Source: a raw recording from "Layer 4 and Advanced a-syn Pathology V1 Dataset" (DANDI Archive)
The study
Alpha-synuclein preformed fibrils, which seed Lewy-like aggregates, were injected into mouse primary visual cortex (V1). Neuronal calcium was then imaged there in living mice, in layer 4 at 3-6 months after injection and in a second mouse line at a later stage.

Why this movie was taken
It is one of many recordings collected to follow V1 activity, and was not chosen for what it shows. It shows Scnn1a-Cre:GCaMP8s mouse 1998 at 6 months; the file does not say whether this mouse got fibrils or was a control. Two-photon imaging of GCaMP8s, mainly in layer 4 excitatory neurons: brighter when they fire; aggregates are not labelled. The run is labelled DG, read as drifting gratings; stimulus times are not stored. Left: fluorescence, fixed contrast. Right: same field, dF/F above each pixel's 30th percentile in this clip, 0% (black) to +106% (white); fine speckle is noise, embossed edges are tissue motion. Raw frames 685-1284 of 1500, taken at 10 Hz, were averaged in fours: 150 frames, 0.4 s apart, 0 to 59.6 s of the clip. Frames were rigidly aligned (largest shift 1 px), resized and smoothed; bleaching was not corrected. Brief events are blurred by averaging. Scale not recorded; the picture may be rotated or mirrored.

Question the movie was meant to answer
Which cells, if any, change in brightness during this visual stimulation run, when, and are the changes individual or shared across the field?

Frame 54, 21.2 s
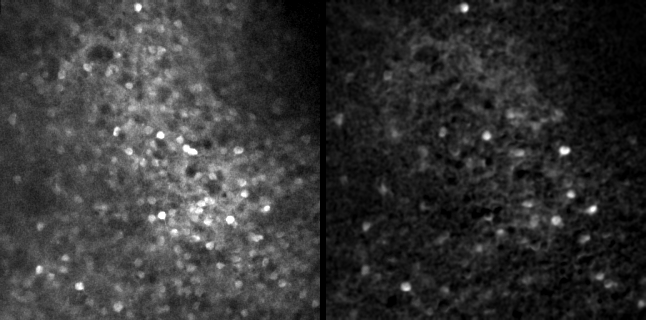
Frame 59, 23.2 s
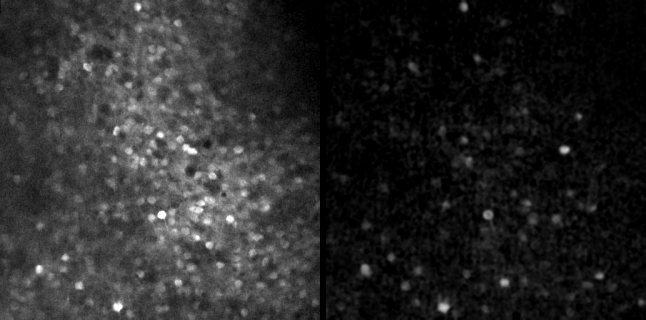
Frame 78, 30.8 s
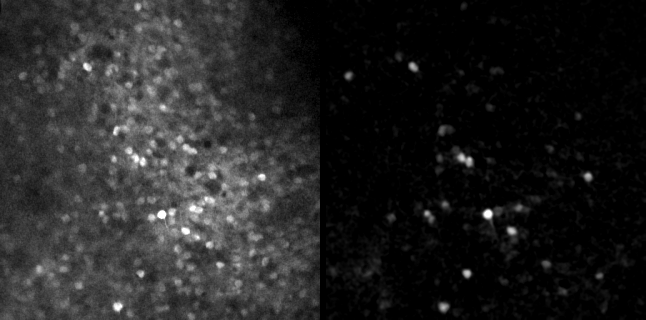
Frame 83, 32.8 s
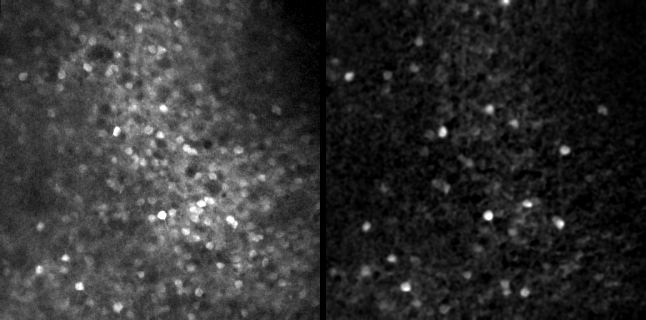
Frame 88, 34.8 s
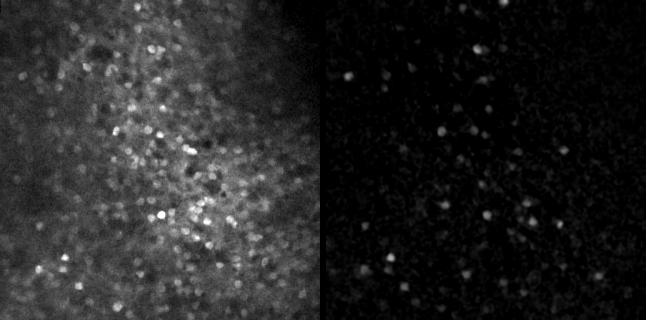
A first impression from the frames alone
A neuron that often fires when the population is quiet, and becomes active only from 20 s. This cell steps up at 20.0, 22.8, 27.2–28.4, 40.0, 42.8 and 52.0 s, mostly late in the cycle or with the field near-silent (for example 40.8 and 52.4 s). In the first 20 s it is not conspicuous, so it appears to change state during the clip as well as keeping unusual timing. A response to grating offset, tuning to a blank screen, release from inhibition or spontaneous bursting are all possible. It also strengthens with the shared rise at 29.2 s, so opposite timing is not absolute.

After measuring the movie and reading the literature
One neuron's sharpest jumps miss the shared bursts
In a mouse's visual cortex, where most responding cells brighten together about every 4 seconds, one cell stayed dim for 20 seconds and then had active spells whose five sharpest jumps all fell between the shared bursts, although its overall brightness did not follow or oppose them.

Tests that are missing come first. Stimulus times, running, pupil and the other 90 s of the run are not supplied, so no cause can be tested, and the same cell could not be found in another run.

Most responsive neurons here brighten together: their sharp rises repeat every 3.99 s, as regularly shown gratings would cause (inference). The reader picked one bright neuron at the lower edge and said it becomes active only after 20 s and often fires when the others are quiet.

The first statement is partly right. The cell is dim until 19.6 s, then jumps, and for a split at 20 s its gain is the largest of 292 cells. The surrounding cells do not change and the steps centre on the cell body. But when the dividing time is not chosen by eye, slow fluctuations like its own would give as big a change 7% of the time, and the level later drops partway back. Another cell gains more at 49 s, and in another run of the same mouse 12 cells gain and 12 lose comparably. This is a cell with active spells, not a proven change of state. The clip also starts in the middle of the run, so earlier spells could be hidden.

The second statement is right for sharp jumps only. All 5 of the strongest fall in the half of the cycle that holds a quarter of other cells' jumps. That remains unusual after correction for 44 active cells (p 0.012), though not at the strictest threshold (3 of 3, p 0.09-0.12), and the window and the cell were both chosen after looking. Counting smaller jumps removes the preference, and one at 37.6 s comes near the shared onset. The cell's overall brightness is neither higher nor lower when the field is quiet, and is not significantly locked to the cycle. Its coupling is the lowest of 44 active cells by one measure; by another, 3 are lower.

I narrowly prefer a weakly coupled cell with slow spells of activity. A late or offset response of varying strength is close behind: 4 of 44 active cells here and 6 of 51 in another run prefer the quiet half, more than expected. Tuning to particular gratings was not supported, and disease effects cannot be judged.

Weakly coupled cells and state-driven changes are already described in mouse visual cortex. What is left is one cell's timing, from five jumps.

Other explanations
(1) Late, grating-offset or blank-screen response whose gain varies: about 0.35 (raised after). For: 5 of 5 strong steps 1.6-2.8 s after shared onset; 4 of 44 cells here and 6 of 51 in another run share the preference, above the 0.8 and 2.3 expected. Against: no clear late step in cycles 7, 8, 11 or 14 (14 is truncated), step at 37.6 s near onset, phases spread over 1.2 s, no significant locking of the level. Grating duration unknown.
(2) Tuning to particular gratings: about 0.12. For: late steps in all of cycles 4, 6, 10, 12, which resembled each other in one analysis. Against: p 0.06, or 0.15 for cycles after the switch; Mantel p 0.28.
(3) Release from inhibition by the active population: about 0.04. Level equal in quiet and busy frames.
(4) Motion or focus: about 0.02. Shift at most 0.5 px, correlations with the trace -0.12 and +0.23; neighbours within 80 px unchanged, mean -0.02, maximum +0.07, n 32. Depth was not measured directly.
(5) Fibril-related hyperactivity: about 0.02, untestable; injection status unknown and aggregates unlabelled.

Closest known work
Nearest: PMC7224697 (opened, passages). Population coupling varies widely among sensory cortical cells, including weakly coupled 'soloists' (it cites Okun 2015, not opened). Same: a cell little correlated with its population. Differs: a model and data over days. Left as new: only the quiet-half timing of one cell's sharp steps and its onset of activity within a minute; not shown to be a new phenomenon.
PMC9481246 (opened, passages): behavioural state alters mouse visual responses within sessions; population level, with running and pupil measured.
PMC9512619 (opened, passages): fidgets evoke distinct single-cell response types, Scnn1a layer 4 included; needs video, absent here.
PMC8643497 (opened, passages): fibril-seeded mice, raised activity and synchrony in layer 2/3 somatosensory cortex; not independence, not V1.
PMC13171287: seen in search only. PMC13585280: opened by keyword; passages did not show offset responses. Offset responses in mouse V1 are widely known (established knowledge); I opened no paper showing them.

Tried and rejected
Level opposite to the population: not found. Lasting switch with free split point: p 0.07. Phase test with small steps included: not significant. Repeating 20-s sequence: cycle-lag-5 similarity -0.05. Stimulus grouping of cycles: not significant. Finding the cell in other runs: failed.
Processing: averaging four frames and 0.4-s sampling blur step times by up to 0.4 s but cannot create 5 of 5 steps in one half-cycle or a rise in one cell. Excerpting could create 'only from 20 s': the clip starts at raw frame 685, so earlier activity is hidden. Up to 70% of the cell's pixels saturate at 30.0 and 43.2 s, which hides or shrinks steps on the plateau and could bias both phase counts and coupling. A single plane cannot exclude small depth shifts, though unchanged neighbours make this unlikely. No identical successive frames. Spike inference was not tried at this sampling.

